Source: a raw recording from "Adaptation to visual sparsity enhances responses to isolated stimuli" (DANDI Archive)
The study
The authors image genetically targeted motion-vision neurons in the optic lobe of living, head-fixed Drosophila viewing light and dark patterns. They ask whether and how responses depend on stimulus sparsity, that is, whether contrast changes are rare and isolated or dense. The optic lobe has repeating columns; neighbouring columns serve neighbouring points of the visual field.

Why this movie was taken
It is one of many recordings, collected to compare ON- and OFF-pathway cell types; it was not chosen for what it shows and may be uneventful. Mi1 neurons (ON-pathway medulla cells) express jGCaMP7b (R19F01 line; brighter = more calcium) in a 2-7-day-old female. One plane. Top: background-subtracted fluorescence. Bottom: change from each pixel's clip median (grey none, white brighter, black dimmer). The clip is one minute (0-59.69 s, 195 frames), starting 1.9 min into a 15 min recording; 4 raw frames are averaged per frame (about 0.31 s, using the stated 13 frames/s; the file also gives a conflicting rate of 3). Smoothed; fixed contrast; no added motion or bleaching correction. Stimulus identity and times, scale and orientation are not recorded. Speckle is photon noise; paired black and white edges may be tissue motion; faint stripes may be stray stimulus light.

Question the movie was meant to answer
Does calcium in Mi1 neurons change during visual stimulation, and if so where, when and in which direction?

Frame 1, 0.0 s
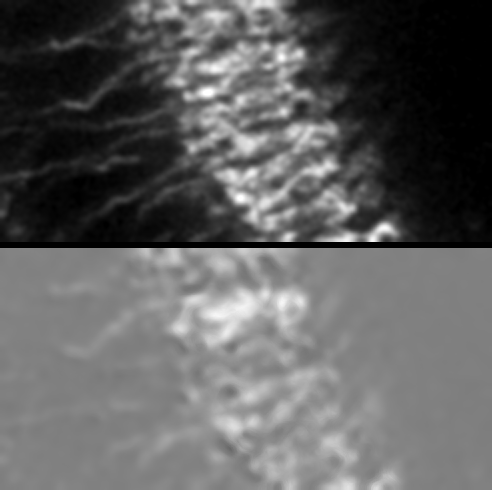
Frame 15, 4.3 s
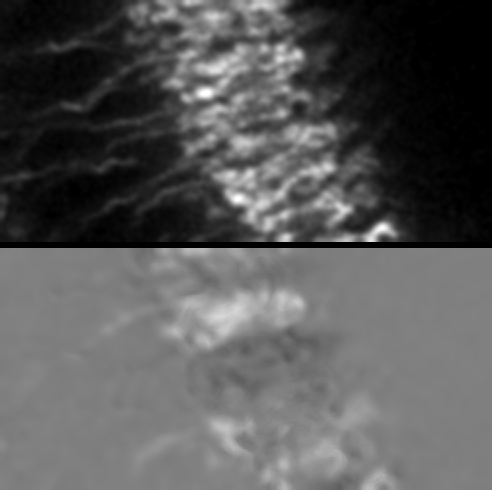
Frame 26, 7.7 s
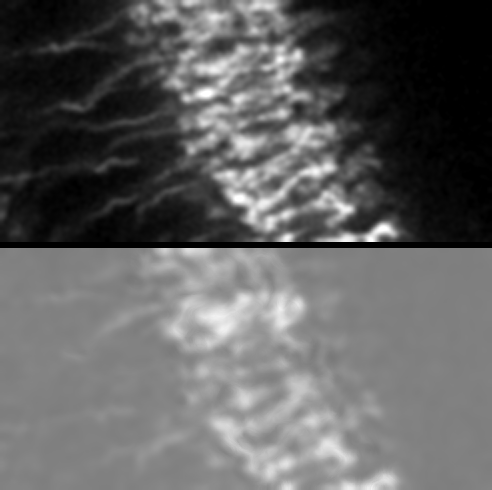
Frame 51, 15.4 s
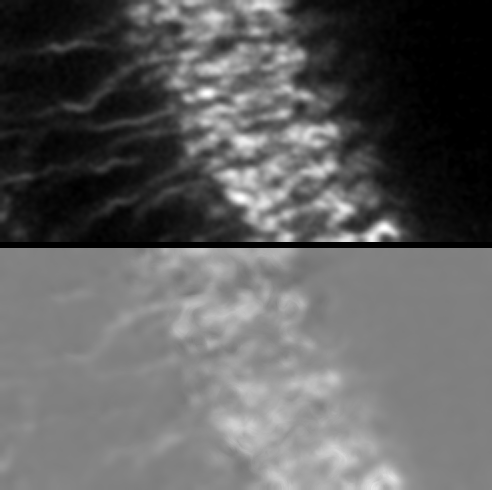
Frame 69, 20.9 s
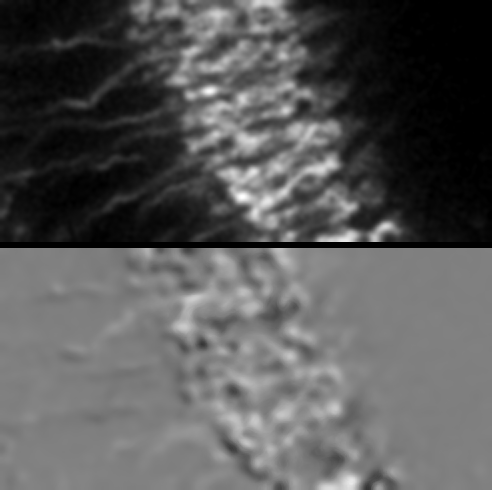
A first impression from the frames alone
The same strip holds a high state for about 14 s, then a low state for many seconds, then turns high again. The patch bright from 0 to 14.2 s occupies nearly the same strip that is dark at 22.2-25.5 s and at 37-41 s, and partly bright again at 49-51 s. Other work describes Mi1 holding a plateau under maintained light (PMC13211874), so a plateau is possible. A near mirror-image reversal of one strip lasting tens of seconds, while neighbours do otherwise, is still striking. Inference: the strip may follow slowly changing local luminance or repeated sparse events, or may switch between two excitability states set by feedback inhibition. Because the baseline is the clip median, the high and low labels depend partly on this one minute.

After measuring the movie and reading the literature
One Mi1 strip contains two separately timed parts
In one minute from one fly, a strip of Mi1 neurons in the visual system is bright for about 14 seconds, and then about two thirds of it dims quickly and later partly brightens while the rest dims about ten seconds later and stays dim, for a cause that could not be tested.

What cannot be settled comes first. The stimulus and its times are unrecorded, the clip is one minute of fifteen, and there is no darkness control or structural colour channel. The cause of these changes is therefore untested, as is any switch between excitability states. All that follows concerns one strip in one fly, with one fast fall and one late return.

The initial bright strip is real: 1.32 times its clip median until 14.2 s. It then declines unevenly to 0.78 at 37-41 s, with a return to 0.97 at 34-36 s, and recovers to 1.02 at 49-51 s. The return is about three quarters of the first level.

The strip has two parts. Clustering on half the frames and reading the others gives a connected core of 852 of 1,324 pixels and a remainder of 472. Relative to flanking tissue the core goes from 1.20 to 0.95 after 15 s, reaches 0.79, and returns to 1.21. The remainder stays at 1.09-1.13 until 25 s, falls to 0.80 and is only 0.85 at 49-51 s. My first report described the core as two small blobs and suggested arbors of one column; that is withdrawn.

Movement is the main threat. Frames matched on tissue outside the strip show the fall in 47 of 47 frames, while the remainder is unchanged. The fall is 0.14-0.22 log units in the strongest strip tiles, against at most 0.093 in 60 outside tiles. The return holds in 8 of 8 matched frames, but the margin over outside tiles is small (0.25-0.31 against 0.21), tissue is sliding and axons dim, so movement may supply much of it.

Other evidence goes against full independence. Both parts rise together at 34-36 s, pose predicts the remainder (r 0.73), and part of its slow fall may be bleaching or drift. An entering axon falls most of nine, but another falls nearly as much.

Processing could contribute in specific ways. There is no depth projection. Averaging four raw frames and smoothing would hide brief events, so repeated flashes could resemble a plateau. The one-minute median makes high and low relative. Neither would create a fall confined to part of one strip; the authors' alignment could affect the late return.

The exact sequence repeats in none of five movies. Slow regional levels appear in one of four other Mi1 movies.

The likeliest reading is different local input to neighbouring Mi1 processes. Mi1 plateaus to maintained light are known (PMC13211874, opened), as are sustained luminance signals in L1 (PMC8967382). What remains new is only the unequal timing within this strip. The full trace with stimulus times would decide its cause.

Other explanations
1. Late return at 49-51 s largely produced by axial movement (about 35% for the return; under 5% for the 15 s fall). For: dx about 2 px, axons dim, outside tiles reach 0.21 against 0.25-0.31 in the strip, A also appears brighter during displacement at 5-7 s. Against: 8/8 pose-matched frames higher; similar dx at 48.0 and 49.5 s with A at 0.87 and 1.41, although dy differs.
2. Bleaching or slow axial drift as part of B's and the general decline (about 30%). For: tissue falls 1.29-fold, pose predicts B (r 0.73). Against: pose-matched B 1.23 v 0.89 relative to flanks. It does not explain A's fall within 1.5 s.
3. Two excitability states set by feedback inhibition (about 4%). For: flat first plateau, fast fall. Against: graded interrupted levels, one dwell; untested by any perturbation.
4. Behavioural state or neuromodulatory gain (about 8%). For: movement near some changes, and shared rise at 34-36 s. Against: the parts separate at 15-25 s and 49-51 s.
5. Stray stimulus light (under 2%). Against: the change follows tissue structure and part of one strip only.

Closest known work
NEAREST, PMC13211874 (opened, passages): Mi1 GCaMP6f shows a transient then a sustained plateau to full-field light, returning at offset; C2 silencing enlarges the peak, which then decays slowly. Same: a Mi1 plateau. Different and left as new: unequal timing of two parts of one strip over tens of seconds, in one movie, cause unknown.
PMC8967382 (opened, passages): L1 has transient and sustained components, the sustained one varying inversely with luminance, with 10 s flashes. Same: sustained luminance signal in the main Mi1 input. Different: lamina cells, not Mi1.
PMC11450186 (opened, passages): luminance gain control in transmedullary neurons with sustained L3/Dm12 signals. Different cells and question.
PMC8371135 and PMC6845231: not opened, search hits only.

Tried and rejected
Whole strip as one unit: rejected after clustering on held-out frames. Group A as two small arbors of one column: withdrawn, since unsupervised clustering makes A a connected 852 px core and the blobs were chosen by threshold; their r of 0.97 is aided by selection and a shared denominator. Two-state strip: unsupported, one dwell. Axon as unique proof of calcium: narrowed, since a second axon falls almost as much (1.21 v 1.25). Axon recovery at 49-51 s: unresolved, as all axons dim. In-plane motion regression: leaves the fall but is weak after 51 s. Fixed-strip dwell counts: misaligned with tilted columns, used only as a rough comparison. Ten searches found no report of such two-part timing in Mi1.

